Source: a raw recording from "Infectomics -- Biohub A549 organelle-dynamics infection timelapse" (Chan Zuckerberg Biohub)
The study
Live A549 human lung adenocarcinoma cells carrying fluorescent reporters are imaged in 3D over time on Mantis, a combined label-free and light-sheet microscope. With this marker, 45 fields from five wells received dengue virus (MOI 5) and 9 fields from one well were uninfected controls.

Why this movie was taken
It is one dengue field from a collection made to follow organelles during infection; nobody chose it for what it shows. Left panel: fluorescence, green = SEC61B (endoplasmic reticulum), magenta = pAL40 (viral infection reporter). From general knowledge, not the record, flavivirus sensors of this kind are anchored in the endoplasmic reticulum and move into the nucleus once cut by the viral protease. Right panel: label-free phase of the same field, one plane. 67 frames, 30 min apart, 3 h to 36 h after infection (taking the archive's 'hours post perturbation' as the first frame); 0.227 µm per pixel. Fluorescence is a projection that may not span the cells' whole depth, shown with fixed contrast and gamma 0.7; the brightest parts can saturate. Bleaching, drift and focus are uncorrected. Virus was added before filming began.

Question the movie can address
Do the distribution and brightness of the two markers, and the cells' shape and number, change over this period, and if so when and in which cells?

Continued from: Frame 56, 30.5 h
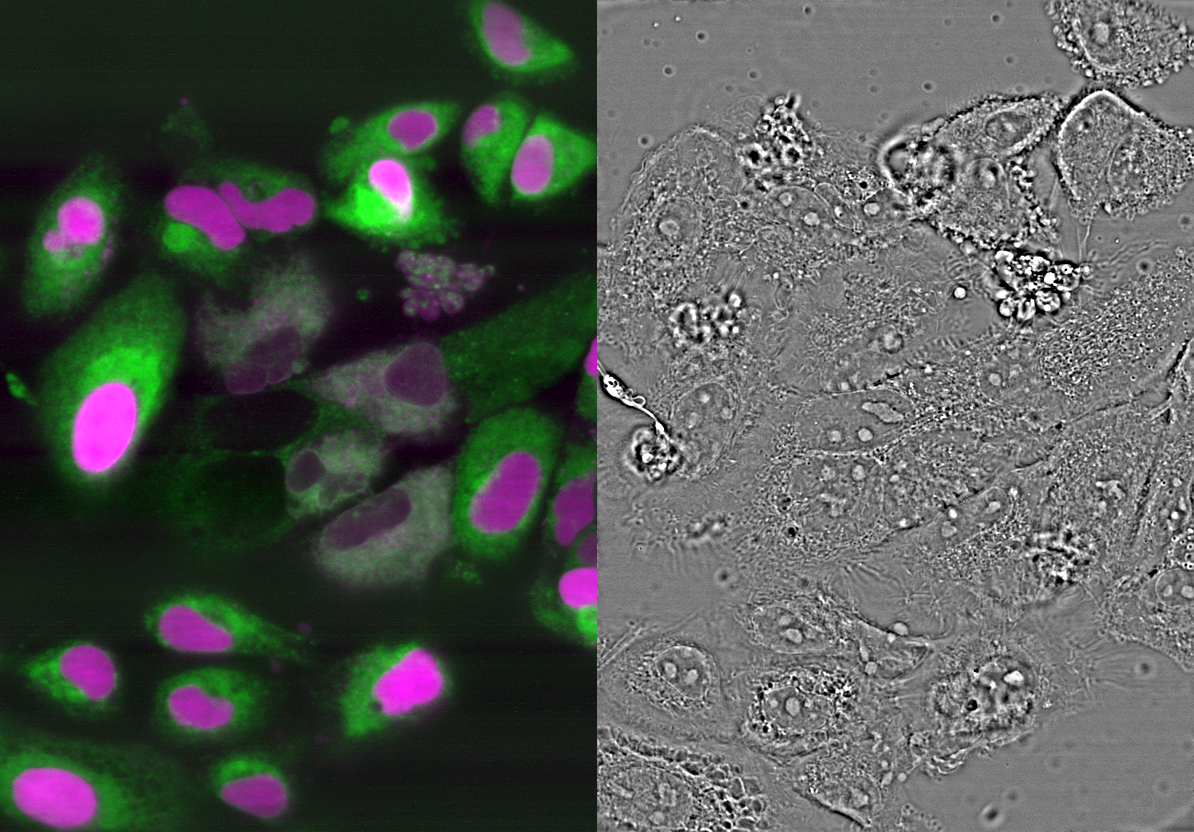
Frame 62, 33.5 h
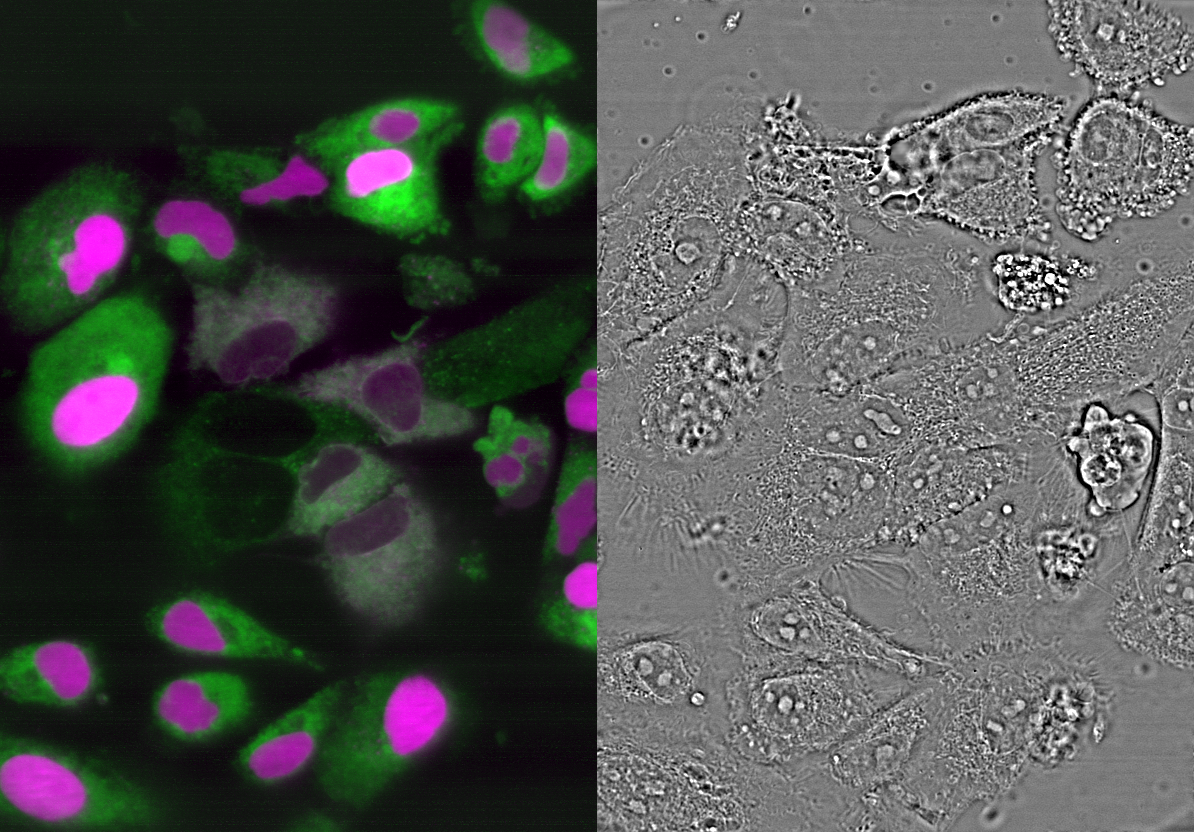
An eighth activated cell dies, again abruptly. The cell right of the binucleate cell is flat with a broad oval nucleus at 33.0 h, but by 33.5 h it is a cluster of SEC61B-rich blebs containing separate round pAL40 bodies, fitting apoptosis. Its earlier, reversible ER clustering gave no clear warning.

The sixth casualty keeps pAL40 in its apoptotic bodies until about 32.0 h, when it becomes diffuse at one side. It is largely gone by 32.5 h, while SEC61B remains. Soluble reporter probably escaped as the bodies' membranes failed, a late stage called secondary necrosis, with membrane-bound SEC61B left behind.

Two suspected deaths did not follow: the SEC61B-rich cell loosens its ER cap and respreads, and the ragged nucleus near the lower edge becomes smooth. The corpse over that second cell shifts to its outer side, whether carried on the surface or engulfed. The dim nuclei remain unactivated, and the deeply lobed one becomes a smoother oval.

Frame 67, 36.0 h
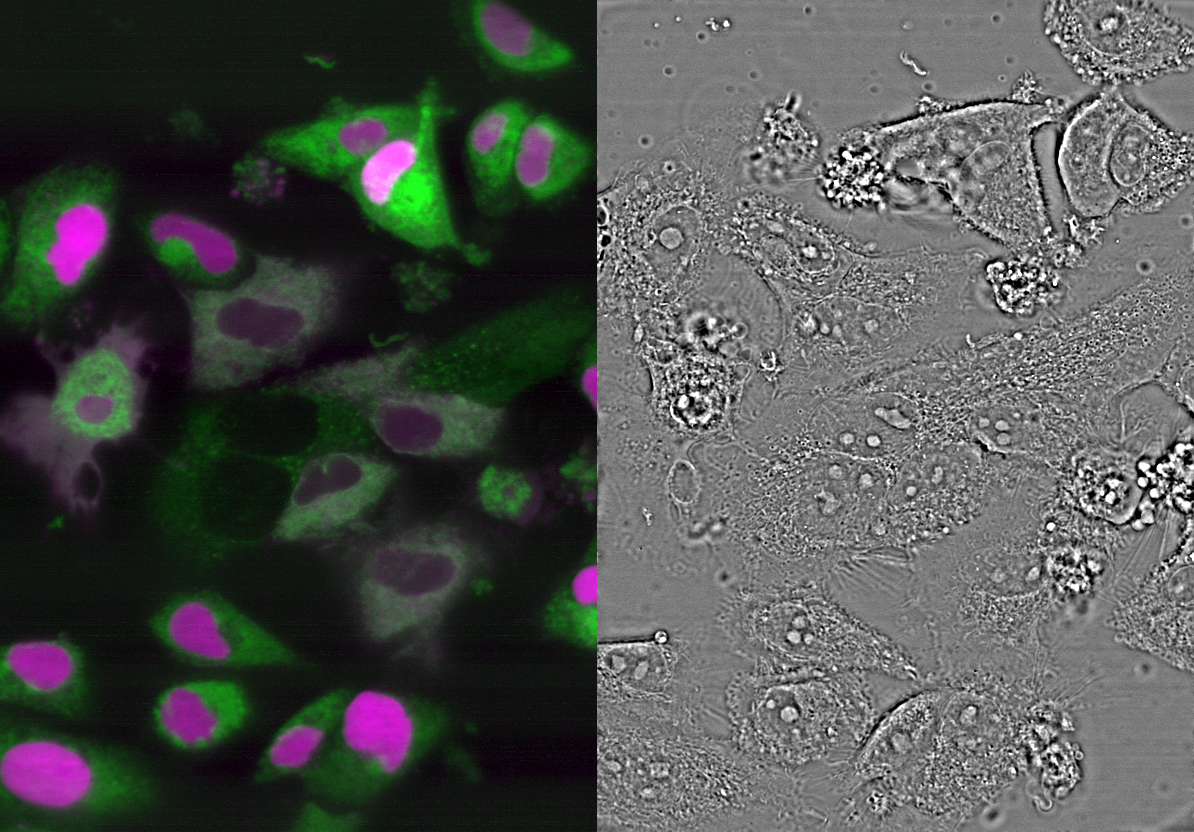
Cell death spreads again among reporter-activated cells. The upper-cluster cell whose nucleus had been pinching since about 24 h rounds up by 35.5 h and is pAL40-containing fragments by 36.0 h, the ninth probable death. A right-edge cell, partly out of view, becomes SEC61B-rich blebs at 36.0 h, probably the tenth. The eighth casualty swells into a smooth sphere by 34.0 h, and its separate pAL40 bodies dissolve into an even haze by 35.0 h while SEC61B stays patchy. The reporter fades only partly by 35.5 h, so nuclear membranes have failed but the swollen outer membrane still holds much of it.

The large activated cell left of the binucleate cell declines more slowly. Its nucleus dims from 34.0 h and the cell contracts from 34.5 h; by 35.0 h its ER packs around a shrunken nucleus while pAL40 enters its retraction fibres. At 36.0 h pAL40 fills thin, ER-poor cytoplasm, and its total has fallen by nearly half. A persistent single nucleus and no daughters argue against normal mitosis; a leaking nuclear envelope is likelier, perhaps with some loss from the cell. Older corpses lie over it, so their uptake could add stress.

The dim-nucleus cells stay attached and unactivated to the end. This links activation with death, but in one field cannot show which causes which.

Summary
Dengue makes its proteins at the ER, where the pAL40 reporter is probably anchored until viral protease frees it to enter the nucleus. At 3 h A549 nuclei were dim and reporter lay in cytoplasm and puncta. The first dividing cell's daughters and an undivided cell at the island's lower edge began gaining nuclear pAL40 by about 7–8 h, close to the 8 h reported for a similar dengue reporter [PMC9640912]. By 20.5 h most reporter-bearing cells had followed, one by one rather than in a single wave. Activated cells still migrated and divided; their released reporter dispersed at mitosis and refilled daughter nuclei within about an hour. Deaths came later and abruptly: one at 13.5 h, one at 23.5–24.5 h, three at 25.5–26 h, and about five more by 36 h, some of them probable. Most blebbed and fragmented as in apoptosis. One corpse kept pAL40 for hours, then lost it within half an hour while SEC61B stayed, as expected if soluble reporter escaped through failing membranes. Two reporter-rich cells beside the binucleate cell never activated; they divided into four daughters that survived to the end.

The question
Partly answered. pAL40 clearly changes distribution, from cytoplasm at 3 h to bright nuclei in many cells at 13.5 h and most at 20.5 h, excluding the dim-nucleus lineage and the binucleate cell, which has almost no reporter. In two uninfected fields nuclei stayed dim to 36 h, even through mitosis, so nuclear filling goes with infection. SEC61B shows no uniform reorganisation: a dense perinuclear mass formed in one activated cell from about 10.5 h and in others by 22.5 h, but sometimes reversed. Uninfected cells can also show perinuclear ER beside a flattened nucleus, and their SEC61B dims at least as much, so general dimming is not an infection effect. Cells divided until 24.5 h, with no later division seen, and deaths then became frequent (25.5–28.5 h, 33.5–36 h), all among activated cells. The uninfected cells still divided at about 32 h and showed no comparable wave of blebbing. Migration across the field edges prevents a simple count, and the controls come from one well, so dengue as the cause of death is likely rather than proven.

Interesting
1. The dim-nucleus lineage stays unactivated for 33 h among activated neighbours, through mitosis. It may be uninfected, restrict replication, or carry poorly cleaved reporter. The pattern is clear, the cause unknown. Staining the same cells for viral RNA and NS3 would separate these. Its puncta also largely disappear, as they do in uninfected cells, so puncta loss does not indicate cleavage.

2. Sister cells met different fates. One daughter of the first division died at 13.5 h; the other, which activated up to an hour earlier, is almost certainly the cell left of the binucleate cell that declined only from 34 h. Death may depend on stress or apoptotic threshold more than on protease onset. This is one pair; tracking many with a caspase reporter, with and without a caspase inhibitor, would test it.

3. That late-declining cell spread pAL40 into its cytoplasm while keeping one nucleus. Its nuclear envelope probably leaked, though failed import is possible; in other work dengue infection disrupts nuclear pore proteins and its protease is implicated in cleaving them [PMC7354628]. Confidence is moderate; lamin and independent nuclear-import reporters could distinguish them.

